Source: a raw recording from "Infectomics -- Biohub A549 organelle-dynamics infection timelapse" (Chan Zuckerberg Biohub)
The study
The archive collects live 3D timelapses of A549 human lung adenocarcinoma cells carrying fluorescent reporters, uninfected or given Zika or dengue virus, imaged on a combined label-free and light-sheet microscope. With this marker there are 30 dengue fields (MOI 5) and 6 uninfected fields.

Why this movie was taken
It is one of the dengue fields, not chosen for what it shows, and may be uneventful. Left panel: fluorescence, green = SEC61B (endoplasmic reticulum), magenta = pAL40 (viral infection reporter). From general knowledge, not the record, flavivirus sensors of this kind are anchored in the endoplasmic reticulum and move into the nucleus once the viral protease cuts them. Right panel: label-free phase, one plane of the same field. 67 frames, 30 min apart, 3 to 36 h after infection (taking the archive's 'hours post perturbation' as the first frame); 0.227 µm per pixel. Phase is missing in frames 15-17. Fluorescence is a projection that may not span the whole cell depth, shown with gamma 0.7 and fixed contrast; bright parts can saturate. Bleaching, drift and focus are uncorrected. Row C wells look unlike row D whatever their label, so an unrecorded treatment is possible.

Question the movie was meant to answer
Do the endoplasmic reticulum, the infection reporter and the cells' shape or number change over this period, and if so when and in which cells?

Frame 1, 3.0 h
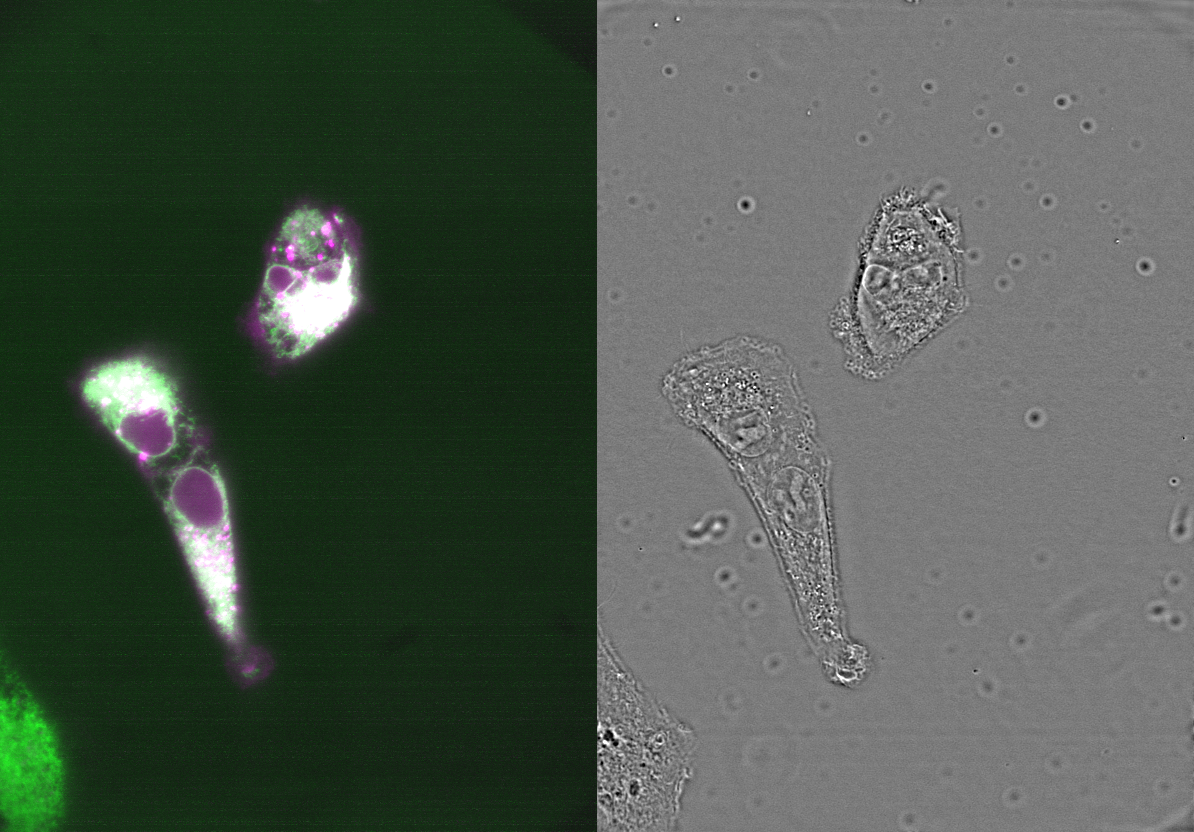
These A549 lung epithelial cells carry SEC61B, a subunit of the translocon through which new proteins enter the endoplasmic reticulum (ER). That network is continuous with the nuclear envelope, which is why SEC61B outlines each nucleus. Dengue translates its polyprotein on ER membranes and remodels them into replication sites. The pAL40 reporter should sit on the same membranes until the viral protease frees a fragment to enter the nucleus, so the movie tests whether reporter relocation, ER reorganisation and cell damage occur, and in what order. A similar ER-anchored reporter in dengue-infected U2OS cells began moving into nuclei about 8 h after infection (PMC9640912).

At 3 h the sparse cells are spread and attached, with intact nuclear rims and textured cytoplasm. The tapered body holds two nuclei with dense ER massed at opposite ends and only thin strands between them; it could be two closely joined cells or one binucleate cell, as phase shows no clear boundary. The compact group beside it has small, tightly apposed nuclei and bright reporter puncta, possibly aggregates or lysosomal material. pAL40 largely overlaps the ER, but the nuclei already hold a moderate, even signal, about half as strong as the cytoplasm. Uninfected cells of this line show the same at this time, so it is a baseline leak, and infection must be judged by nuclear pAL40 rising relative to the cytoplasm. The cell at the field's edge shows SEC61B but little pAL40, so it may be unable to report infection.

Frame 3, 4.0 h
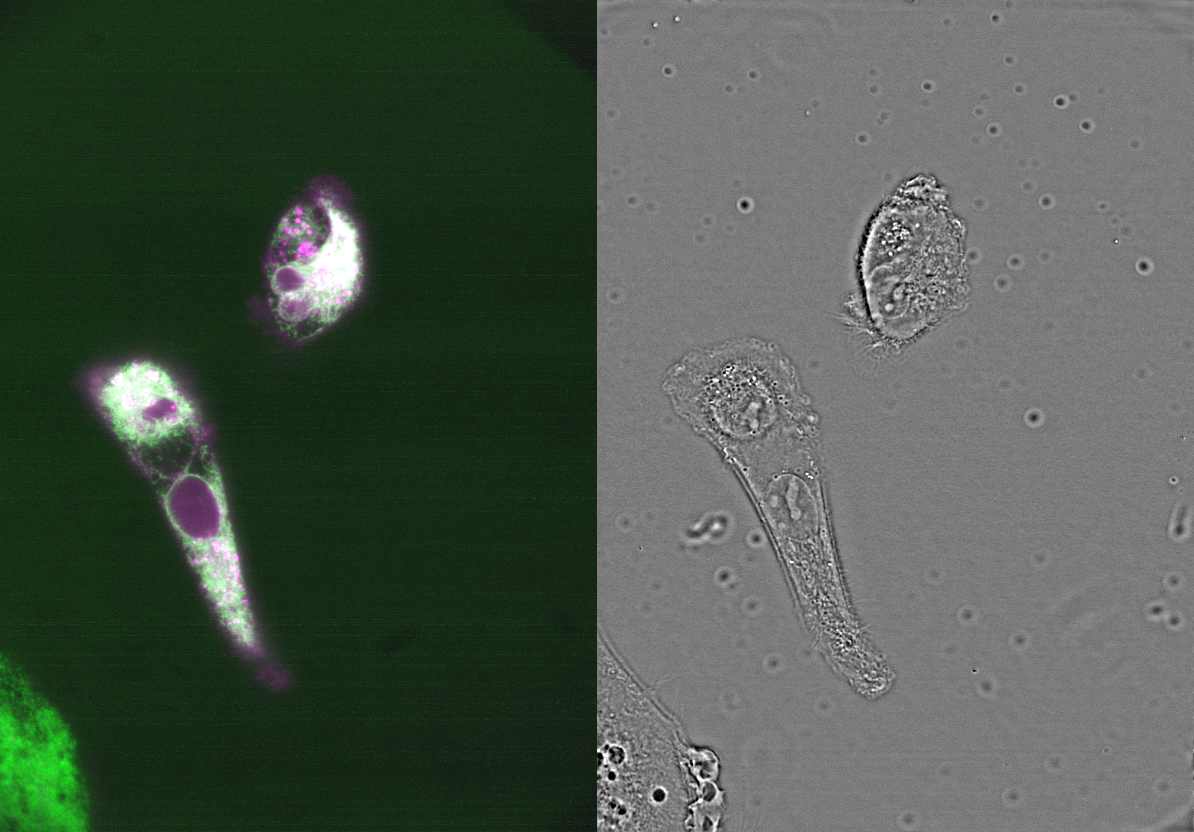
The cells are rearranging their interiors and edges, with no sign yet that the viral protease has cut the reporter: in the tapered body's smooth-rimmed nucleus, pAL40 falls by about a fifth from 3 h and stays about half the cytoplasmic level. In the tapered body, the nucleus at the broad end moves away from its partner, their centres separating from about 18 to 23 µm, as ER spreads around and over it. It looks smaller in SEC61B, but phase still shows it round and full-sized, so it is probably covered by ER rather than shrinking. The sparse zone between the two ER masses widens with that movement, while the narrow tip changes from a knob to a smoother, extended process.

The compact group draws in and turns over the hour. Its two small nuclei shift together to lie along one side, and the dense ER becomes a crescent beside the puncta-rich region. Thin fibres left at the retreating edge suggest ordinary adhesion-limited retraction. The shared ER suggests one binucleate cell curled around a neighbour or internalised body, but this is unproven. The edge cell remains spread beside a newly arrived, ruffled protrusion or cell fragment.

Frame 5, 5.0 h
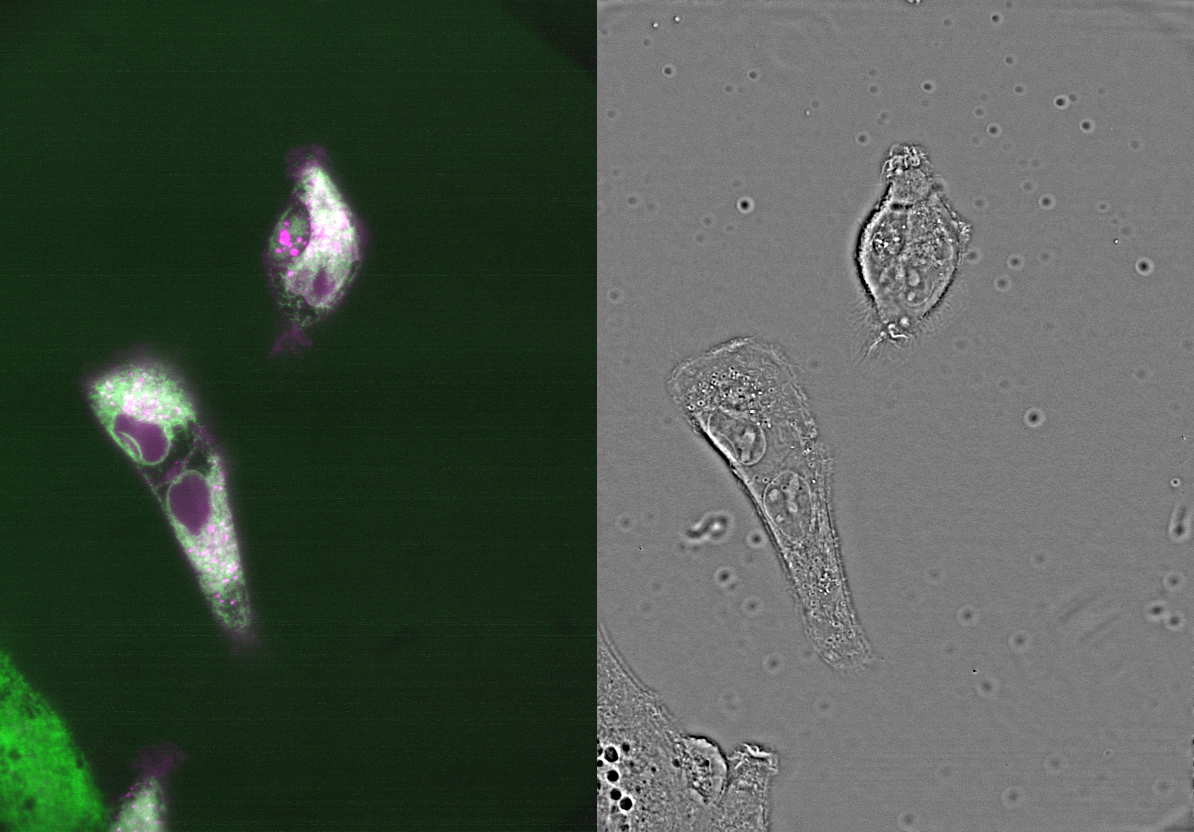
The tapered body is moving its nuclei and shortening, still without evidence of reporter cleavage: pAL40 in its smooth-rimmed nucleus has dropped by about a third since 3 h and falls slightly against the cytoplasm, the opposite of nuclear entry. Its broad-end nucleus emerges full-sized from the ER and slides about 7 µm toward its partner, confirming that it had been covered rather than shrunken. A curved SEC61B line across it, visible from 4.5 h, is probably a nuclear-envelope fold made as the cytoskeleton pushes or squeezes the nucleus. The ER is left mostly behind that nucleus, while the narrow tip retracts; both fit ordinary cell repolarisation.

The compact group stretches into a spindle with thin extensions at both ends. Its puncta become fewer and larger within the rounded compartment, suggesting clustering or fusion, possibly in lysosomes.

A cell carrying both markers enters beside the edge cell, so the earlier ruffle was probably its leading edge. Its front, like other cell margins, contains pAL40 but little SEC61B, which supports an uncleaved or leaked pool outside the ER as the source of the nuclear baseline.

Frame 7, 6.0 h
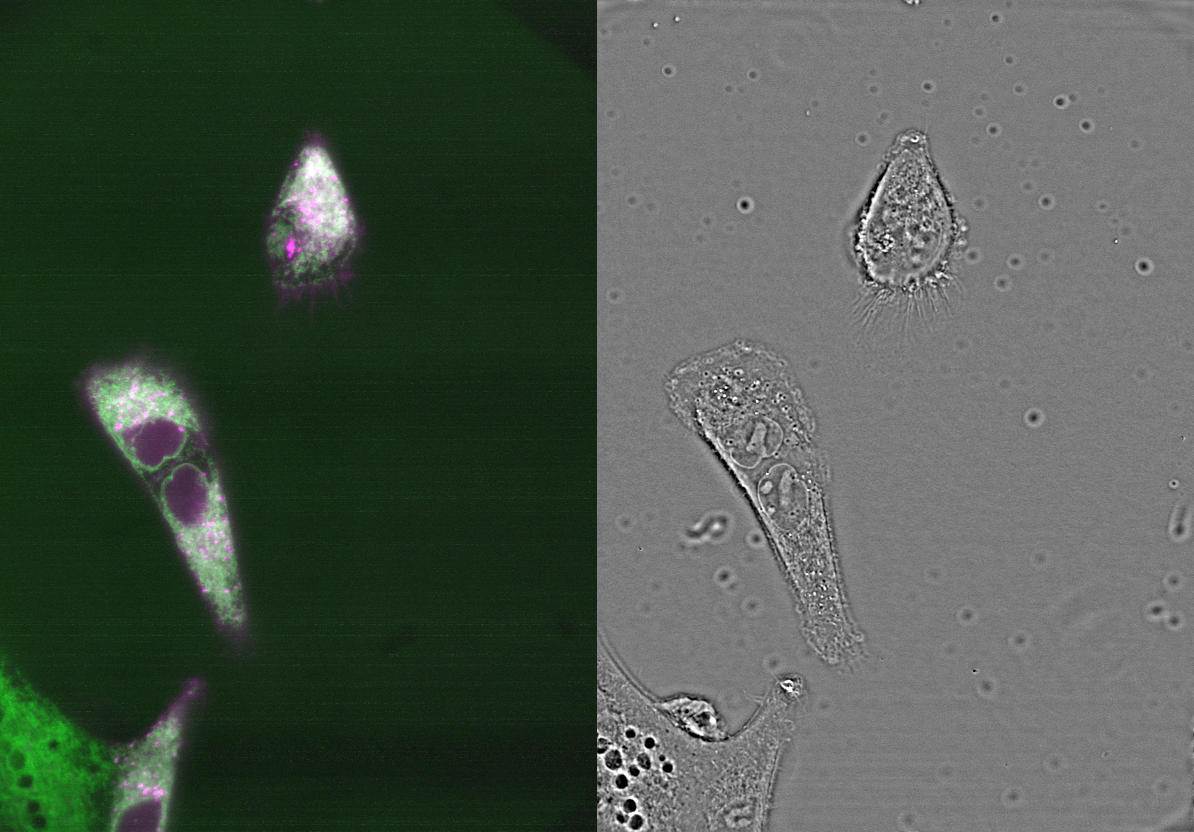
The tapered body is bringing its nuclei together near its middle, to about 14 µm between centres, probably through cytoskeletal pulling and pushing, while its narrow tip draws in slightly. The fold across the broad-end nucleus is gone by 5.5 h, so it was a reversible deformation. By 6 h, SEC61B traces a scalloped rim there, suggesting a slack or unevenly pressed nuclear envelope. The two nuclei nearly touch and no boundary shows between them, but each keeps its own ER mass, so one binucleate cell and two overlapping cells both remain possible.

The compact group drops its lower tail by 5.5 h and becomes a teardrop, with retraction fibres still anchored behind its blunt end. Its two nuclei, briefly exposed at 5.5 h, are then covered again by ER, while phase still shows nuclear texture. Its large puncta gather into one cluster, which continues to favour lysosomes or aggregates.

The entering cell narrows its ruffled front to a thin tip as its nucleus comes into view, with moderate pAL40. In the tapered body both nuclei have lost roughly 40 to 45% of their 3 h pAL40, in step with or faster than the cytoplasm, as bleaching would do; there is still no evidence of protease cleavage.

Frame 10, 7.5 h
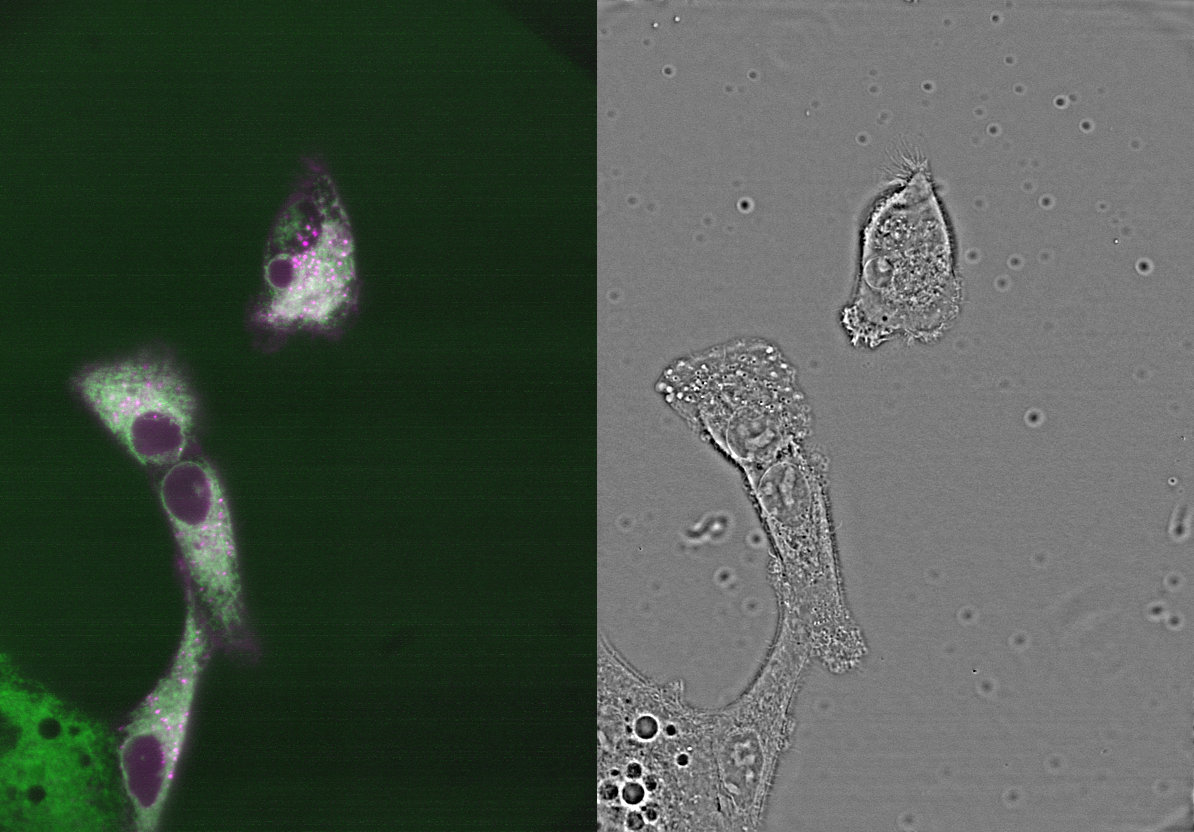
The cells are migrating and making contact, still with no sign of reporter cleavage: nuclear pAL40 keeps dimming together with the cytoplasm, to about 40% of its 3 h level in the lower nucleus. The tapered body now looks like two cells. A pAL40-rich, SEC61B-poor ruffle pushes out beside the nuclei at 6.5 h, and by 7.5 h phase shows a stepped outline and a ridge between the two nuclei, each keeping its own ER mass. The upper nucleus's scalloped rim is nearly smooth again, so its distortion was mechanical and reversible.

The compact group reverses polarity. Ruffles replace retraction fibres at its blunt end by 7.0 h, ER fills that end, and the opposite tip thins onto new fibres. Its clustered puncta spread out, which argues against one fixed aggregate and suits mobile vesicles such as lysosomes. A small round nucleus is exposed again.

The entering cell reaches the lower tapered cell by 7.0 h and slides along it. In the edge cell, the SEC61B-free compartments become fewer and larger, probably vacuoles or lipid droplets fusing or swelling; without a pAL40 readout, this cannot be tied to infection.

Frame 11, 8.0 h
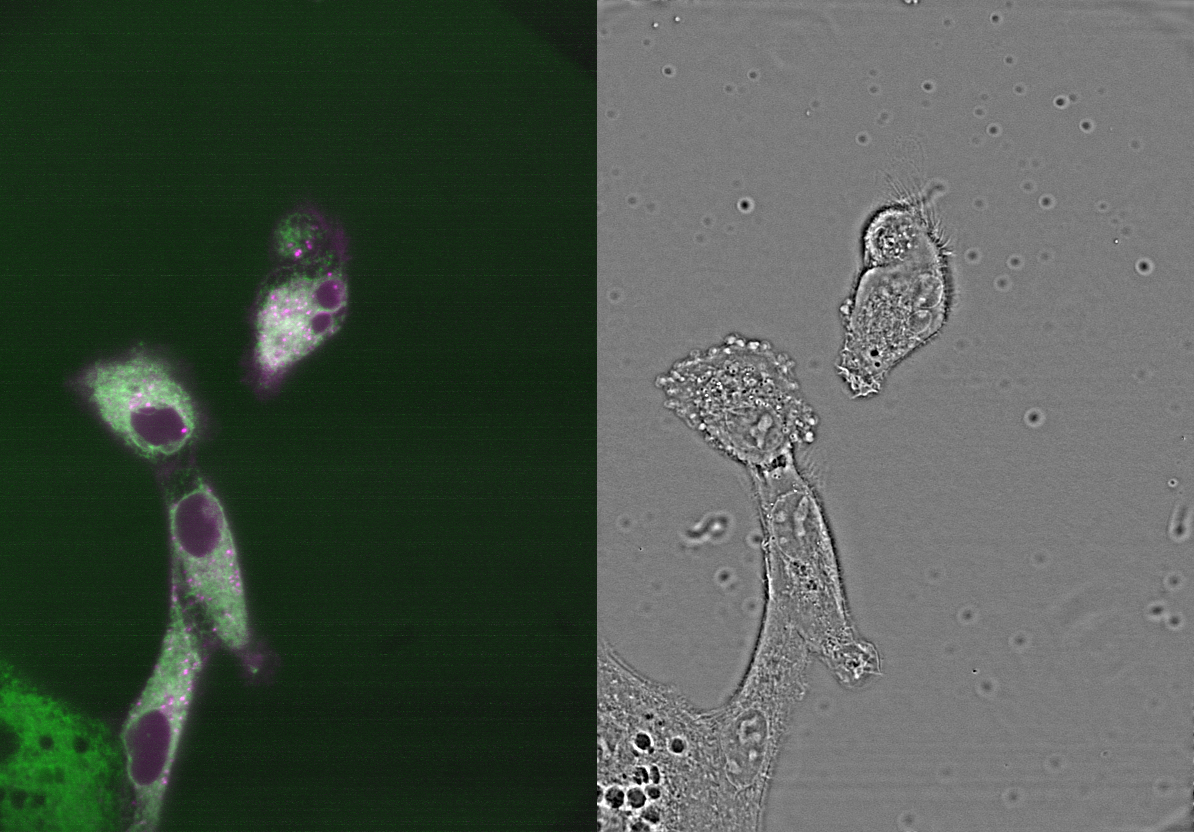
The joined cells are now pulling apart, which strongly supports the two-cell reading. Their nuclei, almost touching at 7.5 h, now lie about 23 µm apart, separated by a narrow neck that is poor in SEC61B and carries faint pAL40, with fine fibres beside it. The upper cell draws in and its margin becomes beaded with small blebs or ruffles, probably from cortical contraction as adhesions release. Its intact nuclear rim argues against late cell death or mitosis. Its nucleus is flattened where dense ER and pAL40 puncta press against it. The lower cell lengthens, and its far end narrows to a ruffled knob.

The compact group advances with its lower end and leaves retraction fibres behind. Two small nuclei share one dense ER mass, favouring a binucleate cell. The dimmer, puncta-bearing compartment now bulges behind a constriction as a rounded body without a visible nucleus, perhaps a trailing lobe or an engulfed remnant.

Nuclear pAL40 in the lower cell is little changed over this half hour and remains well below its cytoplasm, so there is still no evidence of protease cleavage.

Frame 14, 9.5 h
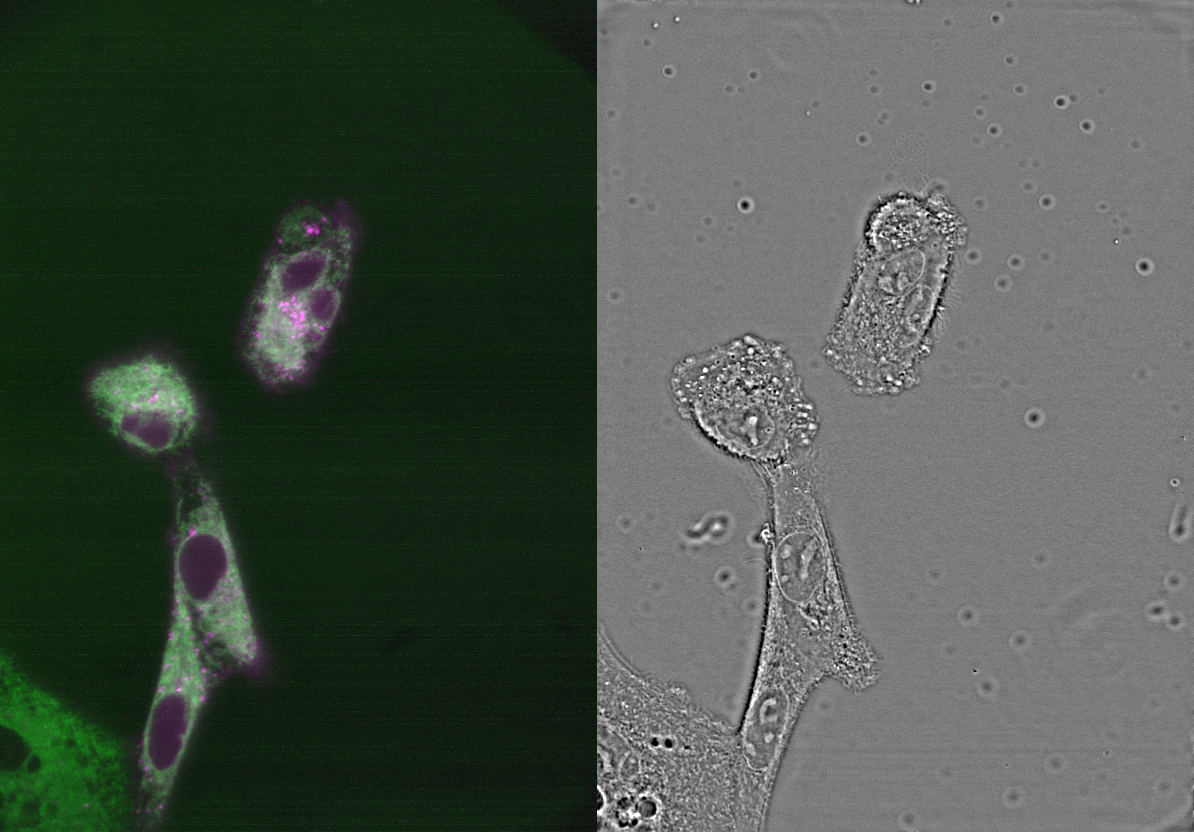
The joined cells continue to separate without breaking contact. The lower nucleus shifts away from the neck, mostly by 9.0 h, while sparse ER tubules extend behind it into the bridge, probably along microtubules. A cluster of dark inclusions appears in phase beside that nucleus at 8.5 h and has largely cleared by 9.5 h, probably transient vacuoles or lipid droplets. The cell's far knob broadens into a pAL40-rich, SEC61B-poor ruffled foot that may supply traction. The upper cell stays compact with a beaded margin; ER crosses its nucleus by 9.5 h, suggesting overlap or an envelope fold, while phase still shows nuclear structure.

The compact group holds a larger nucleus that was hidden under ER, so my two-small-nuclei description was incomplete. Three nuclear profiles at 8.5 h suggest a multinucleate or multilobed cell, though overlapping cells remain possible. By 9.5 h the body has broadened, and its puncta have gathered beside the nuclei, as lysosomes do when carried toward the microtubule-organising centre.

Nuclear pAL40 keeps drifting down and stays below half of the cytoplasmic level, giving no evidence of protease cleavage; this does not rule out early infection.

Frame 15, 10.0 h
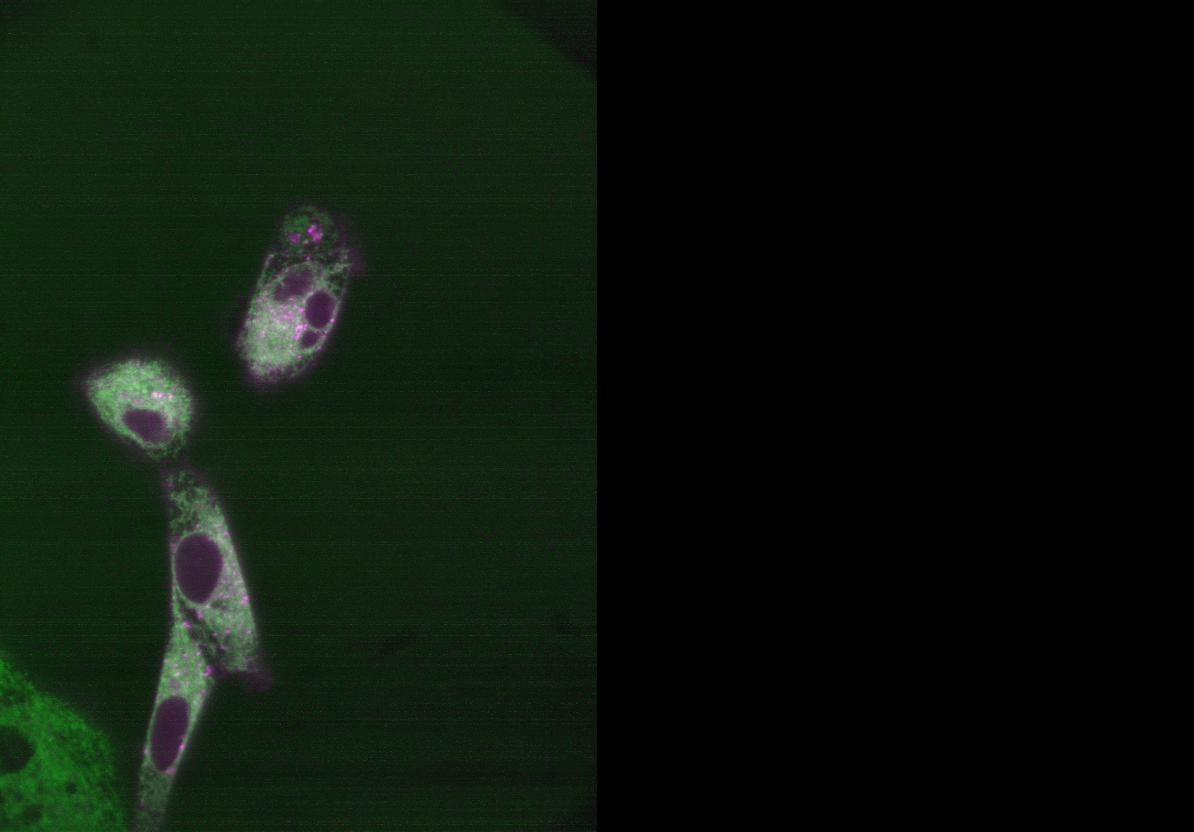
The cells rearrange their ER without any sign that the viral protease has cut the reporter: nuclear pAL40 is steady over this half hour and still only about 40% of the cytoplasmic level in the lower cell. In the upper separating cell, the SEC61B strand crossing the nucleus disappears and leaves one continuous rim around a compact oval nucleus. That again favours a temporary fold or overlying ER over lasting nuclear damage. Beneath it, the lower cell fills its formerly sparse neck with a branching ER network, probably by tubule extension along microtubules or ER flow. The two ER networks come close but do not visibly join.

The compact group again shows three nuclear profiles, including a very small one beside the sharply rimmed middle nucleus, so a multinucleate cell or one with a micronucleus is plausible. Its central puncta loosen from their cluster, as mobile vesicles would. Open ER strands reach toward the rounded trailing body, which keeps its own puncta and dimmer ER. Phase is missing, so whether that body is separate, and whether the smoother cell margins reflect less blebbing, cannot be checked.

